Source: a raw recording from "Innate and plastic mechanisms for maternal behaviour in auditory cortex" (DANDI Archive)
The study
Pups away from the nest emit ultrasonic distress calls, and virgin females can learn to retrieve them while co-housed with a mother and litter. The authors imaged calcium in excitatory or inhibitory neurons of the auditory cortex of female mice while playing tones, recorded pup calls or tempo-morphed calls, to ask how much of the cortex's sensitivity to calls is innate and how experience and oxytocin shape it.

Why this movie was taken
It is one of many recordings collected to compare sound responses across animals, experience and call types; it was not chosen for what it shows. It films excitatory neurons in the left auditory cortex, in vivo, of a pup-experienced (co-housed) C57BL/6 virgin female during playback of prototypical pup calls, those with the most common interval between syllables (session label lists 71b, j6a, 61f). Sound times are not stored. One grey panel: a cell brightens as calcium rises with firing; the indicator is not named. The clip covers 59.14 s at about 3.9 frames per second (raw frames 360-593 of 1220), with a 3-frame (0.8 s) running mean, slight smoothing and fixed contrast. Motion and bleaching are uncorrected. Scale is not recorded; the picture may be rotated or mirrored.

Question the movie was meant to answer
Do excitatory neurons in this field change their calcium signal during playback of prototypical pup calls, and if so, which cells and when?

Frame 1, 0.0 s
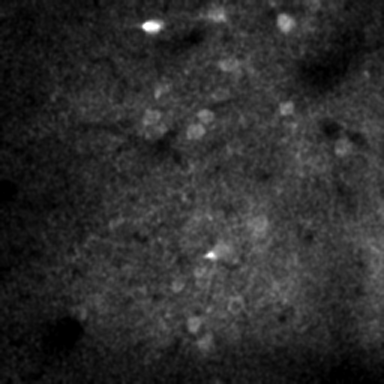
Excitatory neurons of the left auditory cortex lie here within a mesh of dendrites and axons, the neuropil, whose diffuse calcium signal pools the activity of many fine processes. Sound reaches these cells through auditory thalamus and local excitatory connections, while inhibitory neurons, not targeted here, restrain them. When a neuron fires, calcium enters through voltage-gated channels and its indicator brightens within a fraction of a second, then fades more slowly. In auditory cortex generally, such responses are sparse and vary from trial to trial. Playing pup calls at their most common syllable interval to this co-housed virgin tests which of these cells the calls recruit.

At this moment most of the labelled population looks weakly active: a couple of dozen somata stand only modestly above the neuropil. One lower soma is a ring around a dim centre, as expected when indicator stays out of the nucleus; several rounder somata look filled, perhaps from nuclear indicator, higher calcium or the plane of section. Two compact, very bright bodies could be firing cells, but steady, overfilled cells or debris would look the same; only change over time can separate these. The unlabelled gaps are probably blood vessels and unlabelled cell bodies. Whether a call is playing is unknown.

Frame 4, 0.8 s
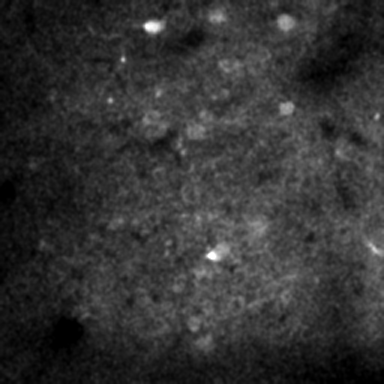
The neuropil brightens across almost the whole field within 0.8 s, which best fits many axons and dendrites gaining calcium together rather than the tissue moving. The diffuse signal between cells climbs by about 15%, while quiet ring-shaped somata barely change and the vessel-like gaps keep their places. Two small puncta at the upper left and a process at the tissue edge emerge from that background, as boutons or thin neurites would if their own calcium rose. Shared input such as a call could drive this, and so could a change in arousal; in visual cortex the neuropil responds to stimuli more reliably than neighbouring somata (PMC5519560).

A few somata join modestly: the upper-right soma, and the paler soma beside the central bright body, which itself brightens a little. The upper bright body only begins to dim. Slight motion may still blur some outlines, including the upper of two touching somata, but no soma shows a strong response.

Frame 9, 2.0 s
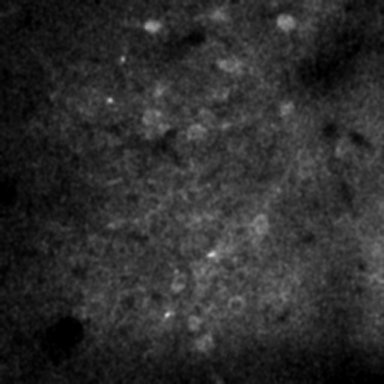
The shared neuropil signal now falls back, and the processes and somata that rose with it lose calcium in place. The two upper puncta peak at about 1.3-1.5 s, just after the neuropil, and then fade, as does the process at the tissue edge. The upper-right soma and the paler soma beside the central bright body also dim at fixed sites. This common decline fits pumps and exchangers clearing calcium after a brief shared input better than the imaging plane sliding away.

Both very bright bodies lose signal as well. The upper one falls steadily from about 0.8 s, and the central one drops fastest just after 1.0 s, shrinking to a sliver as its paler neighbour fades. Both keep their place, so decay after firing is the simplest reading. A soma to the right of the central body resolves into a ring around a dim nucleus as the surrounding haze recedes, perhaps helped by slight refocusing, and a faint process of unclear origin passes near it toward the vessel-like gaps. No new somatic response appears.

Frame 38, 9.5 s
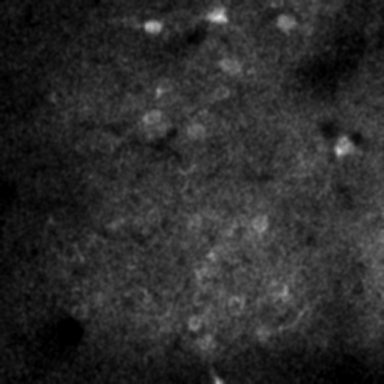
A sparse subset of excitatory neurons now fires in a staggered bout. By 5.6 s a small lower soma and a long neurite light up. By 6.9 s the soma beside the vessel-like gaps brightens with its dendrites, as does a branched structure lower down. The upper-edge cells are brightest at about 7.7-7.9 s. Nearby ring-shaped somata and the unlabelled gaps hardly change, so depth shift cannot explain this. Spikes probably spread back into the dendrites and open calcium channels there; by 9.5 s the signals are falling as calcium is cleared, with somata outlasting most neurites.

The upper bright body dims, then flares in place, so it is an active cell. A straight process passing the central ring-shaped soma brightens together with the branched structure at 6.4-6.6 s while that soma stays unchanged, and a bright spot lies between the two. It is therefore probably a dendrite of the branched cell. Calls could have recruited this subset, but spontaneous activity fits equally well without sound times.

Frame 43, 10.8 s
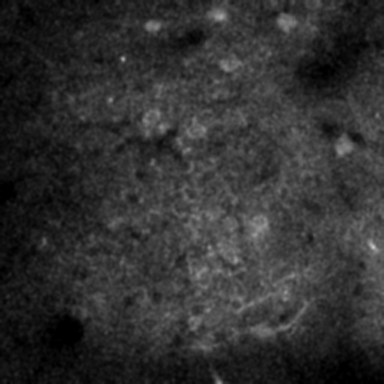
The bout's somata keep clearing calcium while the neuropil brightens across the field again, from about 10.2 s. The diffuse signal rises by nearly a fifth, quiet ring-shaped somata change by only a few per cent and the vessel-like gaps stay dark, so many fine processes are probably gaining calcium together. The two upper puncta and the tissue-edge process reappear at the same sites as in the rise near 0.8 s. The same fibres have thus been recruited twice, about ten seconds apart, which points to a recurring shared input, such as a call, or a recurring change in arousal.

The two brightest upper-edge cells and the soma beside the vessel-like gaps fade steadily, while their upper-right neighbour holds its brightness. A lower neurite brightens by 10.5 s, continuous with a blurred soma and so probably its dendrite; a second, roughly parallel process follows. Slight motion may blur a few outlines. No soma shows a clear new response, so here the input is visible without evident local firing.

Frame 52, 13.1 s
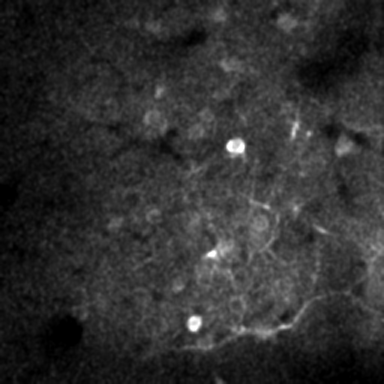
A second sparse firing bout begins as the earlier diffuse neuropil signal recedes. A small lower soma lights up first, by 12.3 s; it also led the first bout. A soma farther up, only a faint ring then, is intensely bright by 12.8 s. A compact central body beside a paler soma brightens last, through 13.1 s. Both leading cells were faintly visible before their jumps and neighbouring ring-shaped somata barely change, so calcium entry during spiking fits better than refocusing. Upper-edge cells from the previous bout keep fading.

Several neurites brighten with these cells, probably from back-propagating spikes. A thin process lies below the upper-central soma and leads toward a branched network around a quiet ring, so that network is probably its dendrites. The long lower process now lights on both sides of the blurred soma, as two dendrites of that cell would. The two upper puncta dim by 12.3 s together with the neuropil they rose with. A call could have triggered this bout, but so could spontaneous activity.

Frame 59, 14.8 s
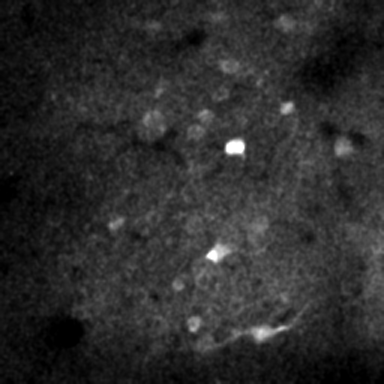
The second bout passes its peak as recruitment widens and thin processes begin to clear calcium. The small lower soma that led the bout decays steadily as a ring, while the upper-central cell fills to saturation by 13.6 s and stays there, pointing to continued firing or slow clearance. More somata join: one above the upper-right streak emerges at 13.3 s, one at mid-left flares around 13.8 s before dimming, and the oval lower soma rises modestly near 14 s, so recruitment remains staggered.

Fine processes below the central bright body peak around 13.3-13.6 s and vanish by 14.8 s, although it stays bright. Faster clearance in thin dendrites would do this, and the surrounding neuropil falls over the same second. The ring-shaped soma nearby also loses its nuclear outline, so a small plane change may contribute. The blurred lower soma now resolves as a bright body with the long process tapering from both sides, supporting the view that these are its dendrites. Whether calls drove any of this remains unknown.

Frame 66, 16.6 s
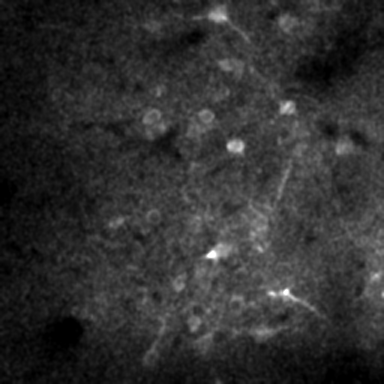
The second bout's cells clear calcium while a third, partly overlapping set of neurites and somata brightens. The saturated upper-central cell dims steadily in place, uncovering a slightly darker centre by 15.4 s, so it is an active neuron recovering after spiking. The lower soma with two tapering processes fades over the same period.

A branched structure just above that soma grows from a faint spot at 15.1 s to a bright node with long arms by 16.4 s. The straight neurite at mid-right brightens with it, as the same pair did at 6.4-6.6 s, so both are probably dendrites of one neuron that has fired again. An upper-edge soma brightens with its processes from about 16.1 s, as does a straight neurite at lower left, and the upper-right soma rebrightens by 16.6 s. Spiking with back-propagation into dendrites would produce this. Some somata look sharper, so slight refocusing may add to it, but the neuropil rises as well, and the near-synchrony after 15.9 s suggests shared drive. A call remains unproven.

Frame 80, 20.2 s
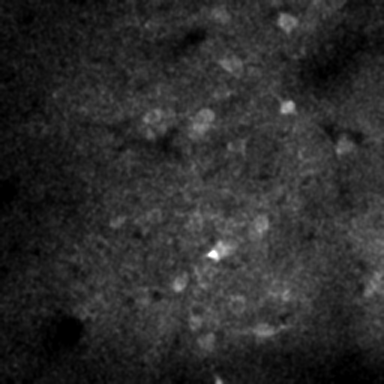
The third bout peaks and then subsides, and it now looks like real firing, which strengthens that reading over refocusing alone. By 17.2 s a ring-shaped soma and its lower neighbour, both dim at 16.6 s, flare together with short branches and a descending dendrite. The neighbouring ring to their left changes little, so a plane shift alone cannot explain the jump. The descending dendrite is gone by 18.9 s while both somata still glow, as expected if thin processes clear calcium faster than cell bodies.

Recruitment stays staggered. A mid-left ring flares at 17.2 s and is faint by 18.4 s, the paler soma beside the bright central body swells in signal through 18.4 s, and a right-edge soma with processes brightens by 17.9 s. At 18.9 s a long neurite joins the right-edge region to the lower soma with tapering processes, which brightens with it. The upper-central cell keeps decaying. The upper-right soma fires a third time, rising from about 18.9 s to a peak near 19.7 s. By 20.2 s it is falling and most cells are quiet, although the central body remains very bright. Shared input, perhaps a call, could explain the clustering, but so could spontaneous activity.

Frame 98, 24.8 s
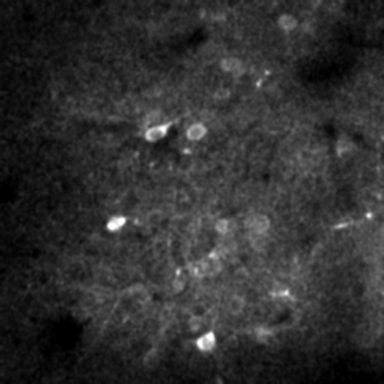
The network falls nearly silent, then a fourth sparse bout begins. From 20.2 to about 23.3 s the upper-right soma and the soma below and left of the central bright body lose signal, as expected while pumps and exchangers clear calcium after spiking. The central bright body also dims in place to a small remnant while a nearby ring-shaped soma stays visible, so it was probably an active neuron rather than debris.

By 24.1 s a branched neurite lights up at lower right, with a straight process at mid-right. Its arms have faded by 24.8 s, when a mid-left soma, a lower soma and two cells beside the vessel-like gap are suddenly bright, one with a tapering process, probably its proximal dendrite. The mid-left cell may be the one that flared in earlier bouts. Some outlines shift, so motion contributes, but the size of these jumps favours spiking. Shared drive, perhaps a call, or spontaneous activity could explain the near-synchrony.

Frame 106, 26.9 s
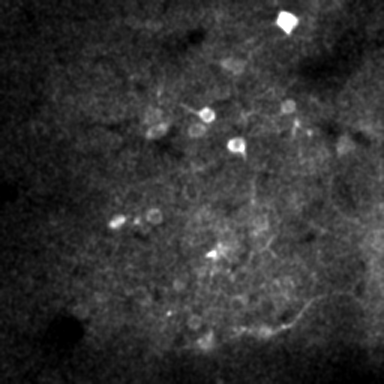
The fourth bout's cells clear calcium while a fifth subset fires, and much of it is the subset seen near 13 s. The two cells beside the vessel-like gap and the lower soma fade mostly from 25.1 s, but the mid-left soma stays bright until about 26.1 s, suggesting longer firing or slower clearance. The right-hand upper-edge cell then rises alone from about 25.7 s and saturates by 26.6 s.

Two somata near the vessel-like gap follow between 26.1 and 26.9 s, each with a process that is probably a proximal dendrite. The lower of them is the upper-central cell that fired at 12.5 s, and the other flared at 17.2 s. The central bright body, the branched network below the upper-central cell and the long neurite with its lower soma also brighten again, as they did around 13 s. Neighbouring rings barely change, so this is spiking rather than refocusing. Repeated recruitment of the same group suggests linked inputs or a recurring drive. Frame averaging blurs onsets, and a call remains unproven.

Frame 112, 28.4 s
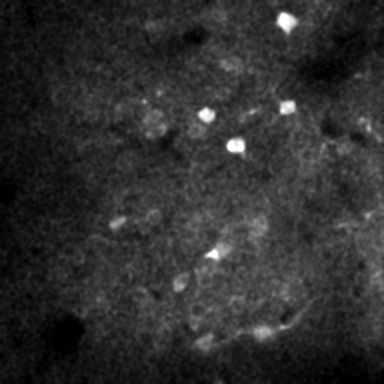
The fifth bout peaks, and the cells recruited last hold their calcium while thin processes lose theirs. The two somata with proximal dendrites saturate by 27.4 s, hiding their dim nuclear centres, and so does the central bright body, with the paler soma beside it. The upper-right soma climbs until about 27.6-27.9 s. Their positions stay fixed, so continued spiking, or slow clearance after a burst, is likely. By 28.4 s one shows a faint centre again, suggesting decay has begun. The right-hand upper-edge cell is still very bright, whereas the mid-left soma keeps fading.

The long neurite and the arms of the central branched network are brightest around 27.1-27.6 s, then fade while their probable somata stay bright. Thin processes have a high surface-to-volume ratio and would clear calcium faster, and the neuropil falls with them; slight refocusing may contribute. The oval lower soma brightens gradually as well, probably from modest firing. Overlapping activity in several cells fits shared drive, though it does not identify a call.

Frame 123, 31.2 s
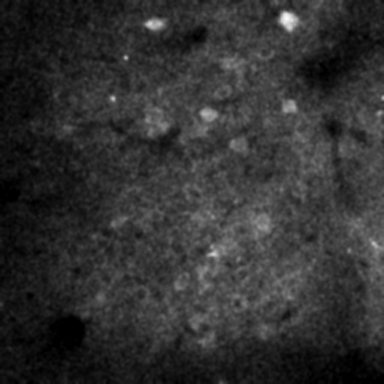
The fifth bout's cells clear calcium while a single upper-edge neuron starts firing. The three bright somata around the vessel-like gap fade in place through 31.2 s, the lowest falling from saturation to a pale profile and losing its visible proximal dendrite. Decay over two to three seconds suggests a large calcium load or a few further spikes slowing recovery. The long lower neurite is nearly gone by about 30.2 s, and its soma fades too.

The upper-left cell, barely visible at 28.4 s, rises from 29.4 s, peaks near 30.2 s and is already falling by 31.2 s. Its neighbouring gap changes little, so spiking explains the jump best. The right-hand upper-edge cell stays bright much longer, so the two differ in firing or clearance.

Fine neurites appear briefly near 30.2 s, and a vessel-like dark streak sharpens at right, so slight motion contributes. By 31.2 s, however, the neuropil is rising and the two upper puncta have returned at their old sites, as in the rises near 0.8 and 11 s. One cell's firing is weak evidence for a call response, but this third recruitment of the same fibres makes a recurring shared input more likely.

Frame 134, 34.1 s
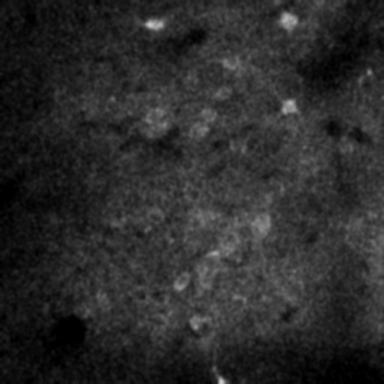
The neuropil reaches its strongest shared rise of the clip so far, about a quarter above its quiet level at 31.7 s, and then the population falls quiet. The two upper puncta and the right-edge neurite with its thin extension peak with it and are nearly gone by 34.1 s. These fibres also brightened near 1 and 11 s, and quiet ring-shaped somata again change far less, so the same inputs or dendrites have probably been driven together once more. The spacing, about ten and then twenty seconds, would suit a repeated stimulus such as a call, although three events prove no rhythm.

Somatic firing stays sparse. The central bright body rises modestly near 32 s. The upper-left cell keeps clearing calcium until about 32.8 s, then rises again by 33.5 s at the same place, a second burst about three seconds after its first. The upper-right soma, left of the vessel-like gaps, also brightens by 34.1 s. At the bottom edge, a thick process with a thin ascending branch appears by 32.8 s and persists, perhaps a soma's apex and its dendrite, from spiking or a small depth shift.

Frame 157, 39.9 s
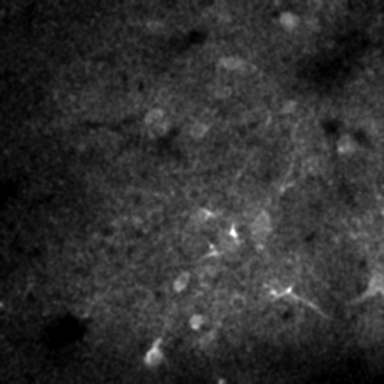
Two separate kinds of activity occur here: lower somata fire a sixth bout, and a set of branched neurites lights up twice around it. The upper-right soma and upper-left cell first clear calcium in place. At 36.1 s two central branched nodes and a right-edge process flash, then are weak or gone by 36.9 s, as brief calcium entry in thin processes would be.

By 37.9 s the small lower soma, which also led the bouts at 5.6 and 12.3 s, has jumped to near saturation, and a bottom-edge soma lights up with an ascending process, probably its proximal dendrite. Their neighbours barely change, which favours spiking. The first then decays to a pale profile by 39.9 s, while the second stays bright, from longer firing or slower clearance.

At 39.9 s the same central nodes return, joined by a right-edge soma and by the lower-right branched neurite. The straight mid-right process brightens with that neurite, as at 6.6, 16.6 and 24.0 s, so one neuron probably owns both and is firing again. Recurrent shared input could explain this; a call remains unproven.

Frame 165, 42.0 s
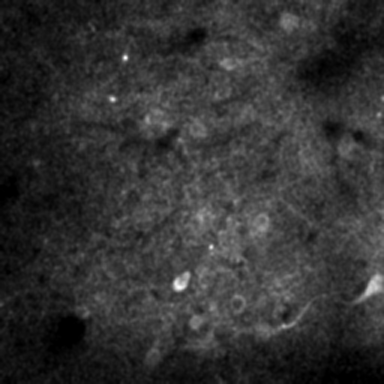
The right-edge neuron and one oval lower soma now fire, while the sixth bout's bottom-edge cell clears calcium to a dim ring and the neuropil rises across the field. The oval soma climbs mainly from 40.2 to 41.0 s and stays bright at the same place, so spiking fits better than refocusing. The right-edge soma brightens over the same second. By 41.2 s its tapering process almost meets the long lower neurite. That neurite, however, was at least as bright at 13 and 27 s while the right-edge soma was nearly dark, and on those occasions the lower soma was bright, so it more probably belongs to the lower soma and only approaches the right-edge cell.

The branched structures fade by about 41.2 s, and a rounded soma profile emerges beneath the upper central node, so that node is probably the cell's dendritic base. By 41.7 s the two upper puncta return at their old sites with the neuropil, the fourth such coincidence, about ten seconds after the last. A repeated shared input, possibly a call, explains that better than a depth shift, because quiet somata change far less.

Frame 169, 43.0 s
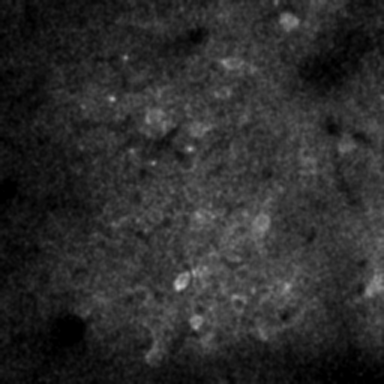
The oval soma, the right-edge neuron and the neuropil clear calcium together. The oval cell keeps its place and outline but falls from near saturation to a moderate ring, uncovering a dimmer nucleus by 42.5 s, as expected when pumps and exchangers extrude calcium and spiking has slowed or stopped. The right-edge soma fades and loses its tapering process, and the long neurite dims over the same second; since many structures decline at once, that shared time course does not assign the neurite to either cell.

The diffuse neuropil signal drops back toward its quiet level by 43.0 s and the two upper puncta fade with it, so the brief shared input has probably ended. A small central punctum vanishes by about 42.8 s and three others appear below the vessel-like gaps, from local calcium changes or slight refocusing. A small lower soma brightens slightly near 42.5 s without a sustained rise, and the bottom-edge cell's ascending process reappears faintly. No new firing is convincing.

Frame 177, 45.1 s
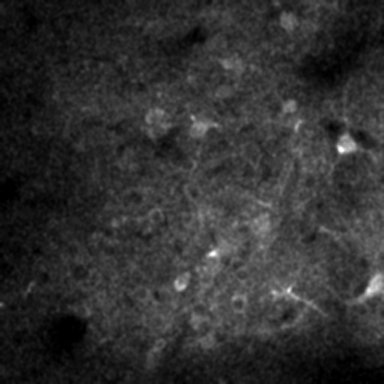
A seventh sparse bout begins, recruiting some of the same cells and processes as earlier bouts. From 44.0 s the compact central body brightens, and a fine process descends from the soma right of the central vessel-like gap, sharpest near 44.3 s. That soma's short upper branches follow, probably its proximal dendrites; a similar descending dendrite appeared there at 17.2 s. The upper-right soma rises modestly by 44.7 s.

The square soma beside the right-hand vessel-like gaps, dim at 44.3 s, is brighter by 44.8 s and near saturation by 45.1 s in the same place, while the lower ring-shaped soma barely changes, so spiking explains the jump. It is the cell that fired at about 7 s. The right-edge soma and its tapering process also rebrighten, and the lower-right branched neurite jumps last, at 45.1 s. That neurite and the right-edge cell also lit together at 39.9 s, so they may share input, though no connection is visible. Recurrent co-activation suggests shared drive; a call remains unproven.

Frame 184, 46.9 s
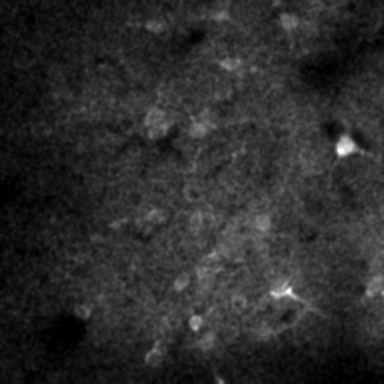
The seventh bout peaks, and the square soma keeps a large calcium load while most of its dendrites lose signal. It is near saturation from 45.3 s, with two thin ascending processes and others leaving its base and right side, as expected if spikes propagate back into the dendrites. The ascending pair is gone by about 46.3 s, yet the soma stays bright, suggesting continued firing or slower somatic clearance.

The lower-right branched neurite is brightest around 45.6-46.1 s, and its node remains bright at 46.9 s. The straight mid-right process peaks with it, as in every strong episode so far, which strengthens the view that both are dendrites of one neuron. The right-edge soma has faded by 46.1 s and lost its tapering process, so it is probably a different cell.

A small round lower soma, the bottom-edge cell and an upper-edge cell with a process brighten near 46.0 s and then dim, which fits brief firing better than a plane change, since quiet somata hold their signal. Staggered timing leaves a call response unproven.

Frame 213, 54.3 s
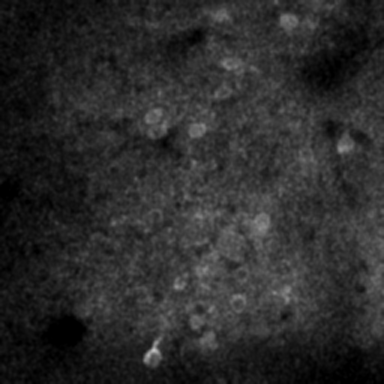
The seventh bout dies away, and late in the interval a smaller episode brings several cells up again. The square soma loses half of its rise in about three seconds, in place, as its large calcium load is cleared. It then rises again modestly at 51.7-52.4 s before fading, so a few more spikes probably prolonged its signal.

The lower-right branched node gives way to a rounded profile by 48.1-49.4 s, so it is probably the dendritic base of a soma just out of plane. Several thin neurites, including one below the square soma, appear together at 48.1 s and are mostly gone by 49.4 s.

The bottom-edge cell brightens with a spot on its ascending dendrite near 49.9 s, and an aligned straight process lights at 51.7 s before the soma flares at 53.0 s; this is probably one cell firing repeatedly. Around 52.2-52.4 s the neuropil, a chain of central neurites and the branched node rise together, and an upper-edge cell with a process follows at 53.0 s. This is weaker than the earlier field-wide rises, and the upper puncta barely take part. Shared input is likely; a call remains unproven.

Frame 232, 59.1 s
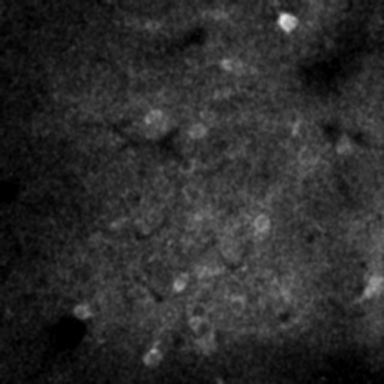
An eighth sparse bout recruits familiar neurons in sequence. The lower-right branched neurite and the straight mid-right process light first and together, at 55.0 s, once more as dendrites of one cell would. By 55.8 s the straight process has faded and the branched one is declining, while the right-edge soma has brightened with several tapering processes, probably its dendrites, and the bottom-edge cell has flared again. The right-hand upper-edge cell jumps alone from about 57.1 s, peaks near 57.8 s, and has lost nearly half of that rise by 59.1 s. Its outline and place hold, so spiking is the best explanation, and this time it clears much faster than after 26.6 s, probably because the burst was shorter.

The right-edge soma outlasts its processes, consistent with slower somatic calcium clearance, and rises again slightly near 58.3 s. It was active close in time to the branched neurite here, as near 40 and 45 s, but stayed dim when that neurite lit at 6.6 s, so any shared drive is loose.

A lower-left soma beside the dark gap comes and goes, perhaps from slight refocusing. Across the clip, excitatory cells fire sparsely and repeatedly; without sound times, none can be assigned to pup calls.

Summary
Excitatory neurons of this auditory cortex show two kinds of activity. Somata fire sparsely: spikes let calcium into the soma and, probably by back-propagation, into dendrites, and pumps and exchangers then clear it. From about 5.6 s small subsets lit up in roughly eight loosely defined bouts, near 5.6-8.2, 12.3-13.6, 16-18, 24-25, 26-28, 36-40, 44-46 and 55-58 s, with isolated rises between them. Recruitment was staggered, and most somata stayed quiet. Many active cells recurred: the small lower soma led at 5.6, 12.3 and 37.5 s, the upper-central cell fired at 12.5 and 26.6 s with much of the same group, the square soma at 7 and 45 s, and the right-hand upper-edge neuron at 26 and 57.5 s. Separately, the neuropil brightened field-wide by about 17-26% at 1.0, 11.0, 31.7 and 41.9 s, with the same small puncta each time, while quiet somata usually changed only a few per cent. Slight motion blurred outlines, but vessel gaps kept their places and quiet structure kept its contrast, so motion does not explain these rises. Neurites often faded while somata stayed bright, consistent with faster clearance in thin dendrites.

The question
Partly. Some excitatory neurons clearly change their calcium signal during the session. At 13.1 s the upper-central and small lower somata are intensely bright; at 26.9 s the right-hand upper-edge cell and two somata near the vessel-like gap, one of them the upper-central cell again; at 42.0 s the oval soma and right-edge neuron. Whether calls caused this is not answered, because sound times are missing. Somatic onsets show no regular timing, so evoked firing cannot be separated from spontaneous or movement-related firing. The neuropil is the better candidate for a response to the playback: its four strong rises are about 10.2, 20.7 and 10.2 s apart, and the field's neuropil tends to rise at one phase of a 5.1 s cycle that also appears, at a similar phase of the frame count, in four other recordings from co-housed mice. A shared playback schedule would produce that, but this was found by looking for rhythms and needs the sound log. Nothing here tests the effect of experience.

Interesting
1. The neuropil may follow the playback when local somata do not. In visual cortex, neuropil responds to stimuli more reliably than neighbouring cells (PMC5519560), so incoming axons and dendrites could carry the call while few neurons here fire. Confidence is moderate: only about half the cycles show a clear rise, and arousal could contribute. Sound times, with silent trials and pupil or movement records, would test it.

2. Calcium lingers differently between cells and between episodes. The right-hand upper-edge cell took about five seconds to lose half its rise after 27 s but nearly halved within 1.3 s after 57.8 s, and the square soma took about three seconds after 45.8 s. Because one cell shows both, longer firing is a likelier cause than fixed buffering or indicator level. The difference is fairly sure, its cause is not. Simultaneous cell-attached recording would separate spiking from clearance.

3. Scattered processes can be assigned by their timing. The lower-right branched neurite and the straight mid-right process brightened together near 6.5, 16.6, 24, 40, 46 and 55 s, so they are probably one neuron's dendrites. The long lower neurite follows the lower soma, not the right-edge neuron whose process only approaches it. Confidence is fairly high for the first and moderate for the second; a depth stack or single-cell fill would trace them.

